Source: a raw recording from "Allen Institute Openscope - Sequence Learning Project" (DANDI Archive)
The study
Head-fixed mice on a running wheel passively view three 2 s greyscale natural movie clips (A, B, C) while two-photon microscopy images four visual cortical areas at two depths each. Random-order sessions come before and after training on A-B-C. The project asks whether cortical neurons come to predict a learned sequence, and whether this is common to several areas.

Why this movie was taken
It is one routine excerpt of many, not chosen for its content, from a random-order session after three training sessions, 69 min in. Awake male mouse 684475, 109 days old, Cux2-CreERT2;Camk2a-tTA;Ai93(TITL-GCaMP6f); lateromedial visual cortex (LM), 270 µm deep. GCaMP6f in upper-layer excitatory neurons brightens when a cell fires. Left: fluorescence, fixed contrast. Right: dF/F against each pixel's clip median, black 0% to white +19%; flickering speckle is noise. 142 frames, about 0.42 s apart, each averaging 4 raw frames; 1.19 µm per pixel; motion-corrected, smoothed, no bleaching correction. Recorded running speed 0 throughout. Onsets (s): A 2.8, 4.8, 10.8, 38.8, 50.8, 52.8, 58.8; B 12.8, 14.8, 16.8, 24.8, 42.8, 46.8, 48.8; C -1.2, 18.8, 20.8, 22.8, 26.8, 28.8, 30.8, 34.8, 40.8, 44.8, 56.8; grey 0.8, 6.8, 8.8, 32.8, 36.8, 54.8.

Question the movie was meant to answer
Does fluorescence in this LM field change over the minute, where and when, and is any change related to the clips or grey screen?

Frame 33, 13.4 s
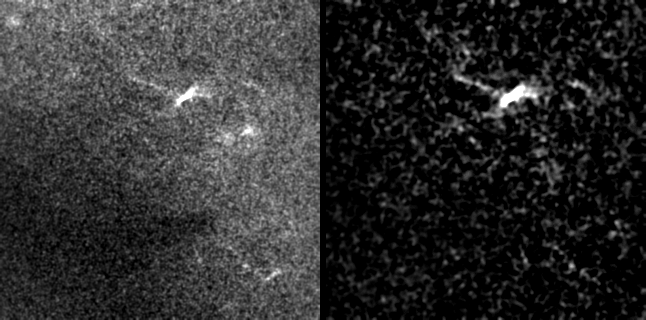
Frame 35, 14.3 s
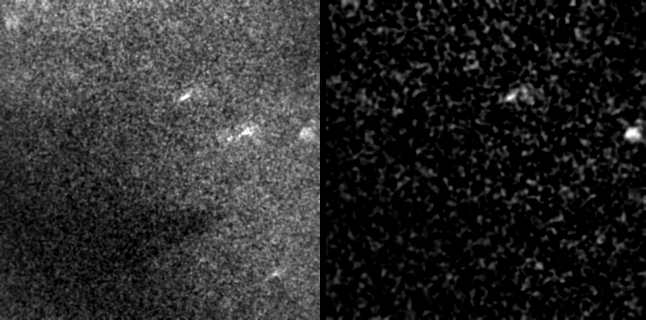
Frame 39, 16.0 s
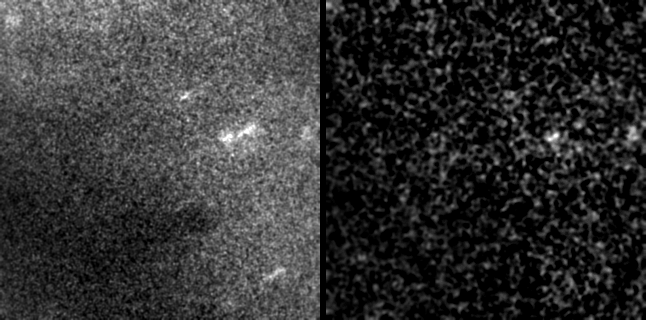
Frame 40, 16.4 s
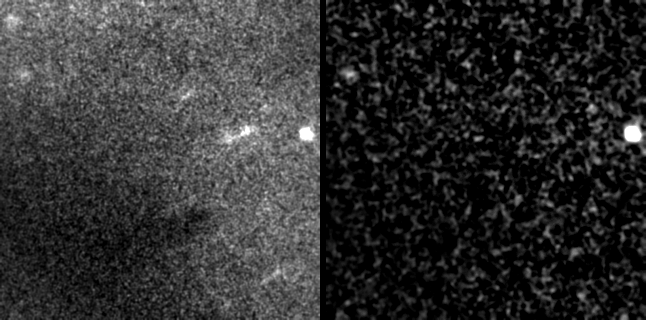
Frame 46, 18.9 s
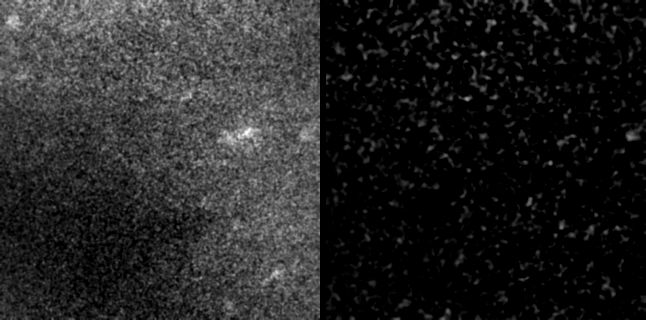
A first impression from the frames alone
Late-B response of the edge soma may depend on the preceding clip: strong after B, late, weak or absent after C. Sorting the seven Bs by the clip before them gives a pattern the notes do not state. B after B (onsets 14.8, 16.8, 48.8 s) gives a ceiling-level burst at 1.6-1.7 s on all three trials. B after A (12.8 s) gives a clear rise at 1.5 s. B after C (24.8, 42.8, 46.8 s) gives a burst peaking only about 2.5 s after onset, no clear burst, and a faint haze. Repetition may prime a slow recurrent build-up, or C may leave suppression or adaptation that delays or cancels the response. C-to-B is also not a trained transition, so learned context is a further possibility. The trials are few, the sorting was done after the fact, and clipping hides true amplitudes. Focus or arousal drift could mimic the pattern, although the B at 48.8 s recovers straight after a weak C-to-B trial.

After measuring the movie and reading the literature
A neuron answers clip B late, but unreliably
One neuron in a mouse's visual cortex fired about 1.6 seconds into the same film clip on two different days, but on only 6 of 18 showings, and there are too few showings to say whether the clip just before decides when it answers.

The decisive test, hundreds of B showings with eye and pupil tracking, cannot be run from these one-minute clips. The only held-out test of the rule did not establish it: B after B 1 of 2 against 1 of 9 otherwise (p=0.35), B after C 0 of 3 against 2 of 8 (p=0.51).

Within this minute the first reader's sorting is right. The edge soma brightens 1.5-1.7 s into B on 3 of 3 B-after-B trials and on the single A-then-B trial. Of three C-then-B trials, one bursts at 2.5 s and two stay below threshold. No A, C or grey presentation averages above 0.8% in that window. Clipping and motion do not make the order. But three of the four strong trials are consecutive, the sorting was done afterwards, and the 'delay' is one trial.

The same soma can be found a day earlier, half cut by the field edge. There it answers 2 of 11 Bs, both at 1.6 s. The clip-locked timing of this one cell is therefore seen on two days, on 6 of 18 showings. Of those two successes, one followed grey and one followed B, and another B-after-B trial was silent. A preceding B is thus neither necessary nor sufficient; a change in probability remains possible. Cutting the main-movie soma in the same way kept 4 of 4 strong trials, though weaker events could be lost.

My reading is an unreliable, clip-locked response whose failures reflect varying state or gaze (65%, inferred). Its evidence is limited. A second late-B cell 340 µm away peaks on the same two trials a day earlier, but the two cells are not correlated in the main movie (r=0.32, p=0.49). In training the soma's largest transient came with the only running, at p=0.10, and only 1 of 9 Bs gave a late-B event (circular p=0.15). It also fired outside late B, at 27.3 s here and at 14.3 and 47.1 s in training.

Processing: averaging four raw frames limits timing to about 0.4 s and cannot produce clip-locked events. The baseline is the clip median, so slow change is not resolved. The excerpt is the real weakness: a minute gives 7 Bs, and a chance ordering in so few trials could produce the whole preceding-clip pattern.

V1 cells are known to answer clips with precisely timed, stochastic episodes of variable gain (PMC8397750, opened). What is left is one LM example, plus an unproven suppression by C (0 of 6, or 1 of 6 with a wider window, against 6 of 12). The record does not report it, and no source paper was found.

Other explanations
1. C suppresses or delays the late-B response (about 15%, of which 10% specifically as the novel case). For: C>B 0/6 versus 6/12 after other stimuli, Fisher p=0.050, including the discovery data. Against: held-out alone 0/3 versus 2/8, p=0.51; counting the 2.5 s burst makes it 1/6 versus 6/12 (p about 0.20, calculated by hand from the counts); A>B was also 0/4 on the earlier day. 2. Repetition primes the response (about 12%). For: pooled B>B 4/5 versus 2/13, p=0.022, mostly discovery data. Against: held-out 1/2 versus 1/9, p=0.35; failure at 10.8 s; success after grey. A probabilistic priming effect is not excluded. 3. Learned-sequence context (about 3%). Against: untrained B>B and grey>B can be strong; the trained A>B was 0/4 on the earlier day and 1/9 in training. 4. Focus, motion, clipping or spill-over (about 5%). Against: stable shifts and landmarks, and events shaped as a soma disk. At 27.3 s the neighbouring pyramidal cell fires strongly; some contamination of that one trial is possible.

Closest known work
Nearest: PMC8397750 (opened, passages). Mouse V1 L2/3 neurons answer repeated natural clips with sparse, precisely timed but stochastic episodes; timing is stable and gain varies over weeks. Same: fixed time in the clip across days, with failures. Differs: V1, GCaMP6s; no preceding-clip analysis in the passages read. What is left as new is only an LM example and an unproven dependence on the preceding clip. PMC10849505 (opened, passages): V1 L2/3 after sequence training; omission-timed activity but little evidence of responses to unexpected order. 250 ms gratings. PMC12803279 (opened, passages): stimulus-specific adaptation suppresses repeats in V1, opposite in sign to repeat-priming. Gratings. PMC2785877 (search abstract only): fading memory of earlier stimuli in cat V1; a precedent for previous-stimulus effects, with 100 ms letters. PMC11787536 (search abstract only): context signals in Allen visual behaviour data; images and task.

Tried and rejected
Clipping as the cause of the order. Drift, whole-field brightness and landmark focus. Preceding-clip rule on held-out trials: B>B p=0.20 and 0.35; C>B p=0.19 and 0.51; with 11 trials these are underpowered, not proof of absence. Half-visible soma as the reason for the earlier day's silent trials: the cut control keeps 4/4 strong trials, though those are about 30% and weaker events could still be lost. Radius and window changes: counts unchanged except C>B 0/3 to 1/3 in the main movie. Running as the gate in training: suggestive, p=0.10. Shared state between two cells: not significant in the main movie, carried by one or two trials elsewhere. Tests not possible here: the full-session trace (hundreds of Bs), pupil and eye position, z-position, and the random session before training.

